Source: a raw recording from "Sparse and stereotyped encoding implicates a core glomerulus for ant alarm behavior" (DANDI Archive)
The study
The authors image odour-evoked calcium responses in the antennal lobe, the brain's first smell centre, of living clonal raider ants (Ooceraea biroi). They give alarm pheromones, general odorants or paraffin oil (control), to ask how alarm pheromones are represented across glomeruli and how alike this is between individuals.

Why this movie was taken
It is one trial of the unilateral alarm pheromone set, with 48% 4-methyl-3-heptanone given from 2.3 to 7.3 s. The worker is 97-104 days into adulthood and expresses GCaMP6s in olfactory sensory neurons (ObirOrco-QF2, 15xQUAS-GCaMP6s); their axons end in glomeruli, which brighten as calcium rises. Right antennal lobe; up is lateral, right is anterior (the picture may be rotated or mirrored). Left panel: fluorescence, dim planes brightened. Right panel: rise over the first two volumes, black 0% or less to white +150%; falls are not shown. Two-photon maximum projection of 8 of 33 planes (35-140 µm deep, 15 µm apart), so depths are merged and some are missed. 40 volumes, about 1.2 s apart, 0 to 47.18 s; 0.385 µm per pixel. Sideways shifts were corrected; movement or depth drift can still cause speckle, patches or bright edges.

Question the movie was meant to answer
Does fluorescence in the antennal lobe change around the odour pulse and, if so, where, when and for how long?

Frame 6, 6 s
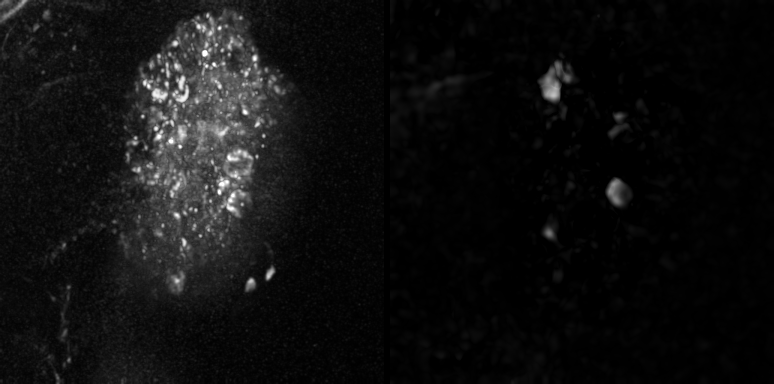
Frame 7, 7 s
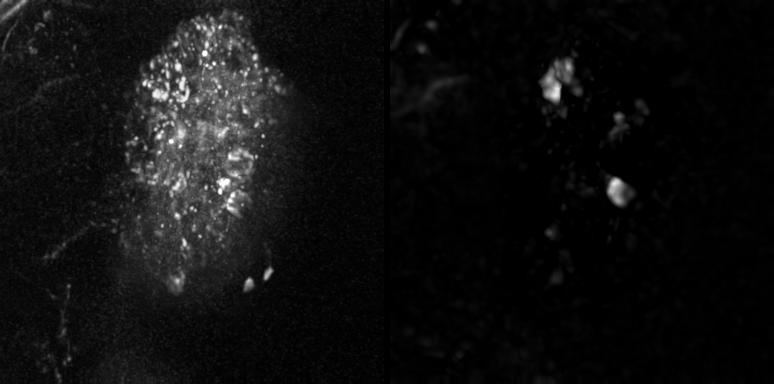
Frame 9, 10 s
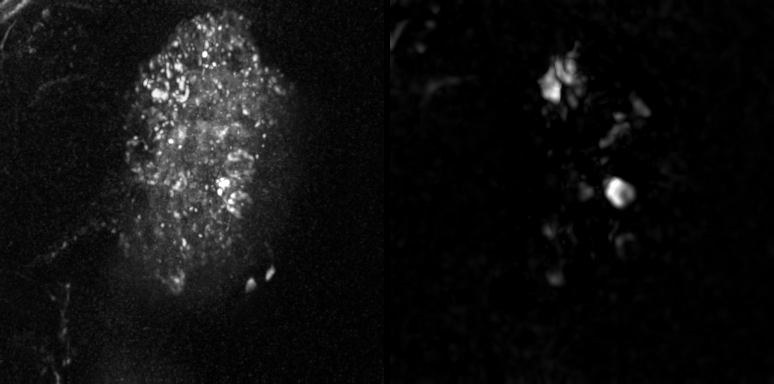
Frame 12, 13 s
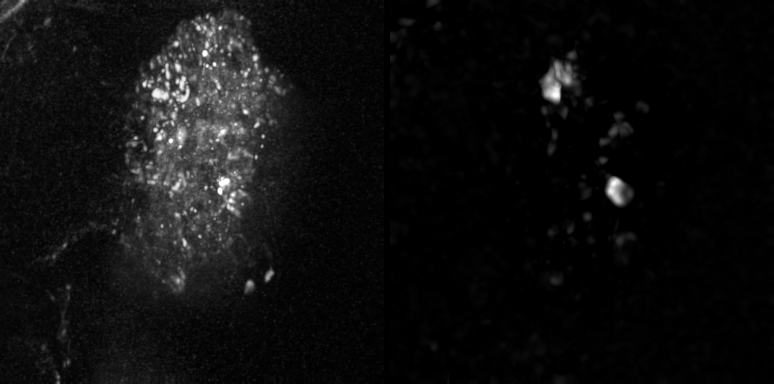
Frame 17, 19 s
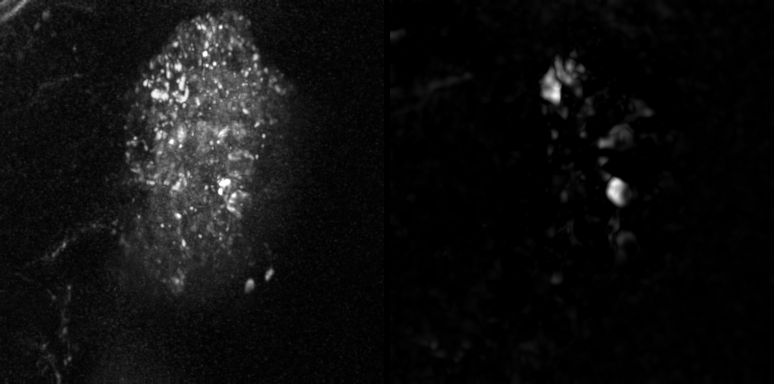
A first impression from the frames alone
One alarm-pheromone glomerulus holds a raised calcium signal for about 40 s after the valve closes, while its partner decays. Frames: the posterolateral core is the first clear riser (4.8 s), stays nearly flat through about 21 s and is still raised and compact at 47 s. The anterior glomerulus rises a volume later, peaks near 11 s and is in fragments by 36-41 s. Both receive the same stimulus in the same trial, so slow odour clearance alone does not explain the split. Established: GCaMP6s usually decays within seconds in other neurons. Inference: a first-on, last-off site could have a more sensitive receptor, a slowly closing receptor, slow presynaptic calcium clearance or local saturation that hides the early decay. The ratio between the two sites could then tell downstream neurons how long ago alarm pheromone arrived.

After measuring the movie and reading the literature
One alarm-scent spot outlasts another in one ant
In one ant's smell centre, in both recordings opened (a strong and a weak dose of alarm scent), one small spot brightened first and stayed partly bright about 40 seconds after the scent valve shut while a second spot largely faded, although tissue drift spoils much of the weak-dose recording and the cause is untested.

The odour concentration at the antenna was not recorded, there is one trial per dose, and only projected planes are available. The cause of this difference therefore cannot be settled here. What can be settled is whether the difference is there.

In one ant, in both of its trials opened, a posterolateral core brightens before an anterior site and outlasts it. In the main trial (48% dose) the core reaches half-peak at 4.8 s and the anterior site at 6.2 s. The core stays near 96-128% above rest to frame 28 and ends at 68% of its peak. The anterior site falls to half by 25.1 s and ends near zero. Part of the onset lag could be scan timing.

Drift and bleaching exaggerate the contrast. The anterior surroundings dim to 0.70 of their start, against 0.86 around the core, and the anterior fall follows lost structure (r 0.64). After normalising to surroundings the sites end at 65% and 13%. The core is hardly clipped, keeps its outline, and no false late spots over 40% appear. The display hides falls, so the anterior zero is partly made by processing.

At 3% the order repeats: half-falls 31.1 and 17.9 s. That recording drifts badly and produces 20 false late spots. Its fairest moment is frames 38-39, when the tissue partly refocuses: core 61-66%, anterior 11-12%. The core's rim, however, fades as fast as the anterior site. In other ants given a related compound, one of three has a possible equivalent in an unstable movie. Paraffin in another ant shows nothing similar.

The likeliest cause, about 55%, is lingering odour read by receptors of different sensitivity: first on, last off. In the main movie earlier-rising discs do fall later (25 discs from a few sites, Spearman -0.86). This relation is absent at 3% (-0.17), and one early site is brief. The two sites' tails also shift unequally with dose, about 7 s and over 16 s, which a single exponential clearance would not give. An intrinsically slow receptor or calcium process at the core stays open.

The nearest paper opened, PMC11265976, plots glomerular time courses in this species and notes slower decline in one glomerulus for 3-hexanone in old ants. Prolonged, odour-specific calcium in receptor axons is known in flies (PMC5960692; PMC3226658). What is left is one pair of glomeruli in one ant for this pheromone. The source paper could not be read and may plot it. A code for time since arrival is untested.

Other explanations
1. PL-specific slow offset (slow receptor, slow odorant removal in the sensillum, or presynaptic calcium stores), about 25%. For: unequal dose shifts; 40 s persistence; known routes in flies (PMC4177743, PMC3226658). Against: both tails look shorter at 3% although peaks are not smaller, and PL is first on, whereas slow snmp1-mutant neurons start late. Untested.
2. Depth drift or bleaching as the whole cause of the split, about 13%. For: ANT's surroundings lose 30%, ANT follows structural loss (r 0.64), and drift makes compact false spots up to 159% in the 3% trial. Against: PL outline constant, no late-only spots in the main movie, 65% against 13% after normalising, order kept in frames 38-39 of the 3% trial. It certainly exaggerates ANT's fall.
3. Saturation hiding early decay at PL, about 5% as whole cause. Display clipping at PL is excluded; sensor saturation is unlikely as PL reached 147-159% at 3%.
4. Different presynaptic inhibition on the two axon groups, about 2%, untested.
The first reader's statement that clearance alone cannot explain the split holds only for equally sensitive receptors. The time-since-arrival code was not tested: no downstream neurons, no behaviour.
Could processing have produced it? The right panel takes the largest rise over 8 of 33 planes against only two baseline volumes and hides falls. It can make false late spots and force ANT to exactly zero. The left panel, also a maximum projection with fixed contrast, shows the same order, so dF/F display alone is not the cause; plane choice cannot be excluded.

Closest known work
Nearest: PMC11265976 (opened): same species, indicator and odour; time series for six glomeruli; notes that 3-hexanone responses in PGb decline more slowly in old ants. Left as new: the within-trial contrast for 4-methyl-3-heptanone between two glomeruli, in one ant.
PMC5960692 (opened): fly receptor axons, 10 s odours with near-square PID-checked pulses; on, off and prolonged calcium responses (medians 25, 44, 27%). Same kind of phenomenon; differs in species, odours and 20 s recording.
PMC3226658 (opened): 5 s odours, odour-specific receptor-axon calcium signals of about 40-90 s, with a delayed store-dependent component; bioluminescence over a region of interest, no comparison of glomeruli in the passages read.
PMC6581506 (opened): sustained receptor-axon calcium in flies, filter speed differing between glomeruli; mainly about sustained stimulation.
PMC4177743 (opened): loss of SNMP1 leaves pheromone neurons firing at 20 s; firing, mutant fly.
PMC5696509 (opened; abstract and one passage read): response dynamics depend on neuron and odorant; fly.
PMC3499765, PMC11449909 (not opened, abstracts only): receptor-dependent dynamics; duration coding.

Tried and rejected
Display ceiling at PL: rejected. Repeated frames and lateral motion: not the cause. Depth drift as whole cause: weakened, not excluded. Long tails without odour: paraffin late map 99th percentile 9%, one isolated 41% spot, no late-only spots over 40% in frames 25-36, but another ant. Other ants: other3 (hexanol 3%) has a posterolateral site (57,148) rising at 5.7 s against 7.2-7.6 s at two others, half-fall 32.3 against 23.7 and 26.4 s, end 23% against 11 and 2% of peak, but structure correlation is near 0.3, other early drift spots exist and the anterolateral site is clipped; other4 and other6 show no convincing equivalent. Sensitivity ordering across sites: holds in the main movie, fails at 3%, with one exception in the main movie.

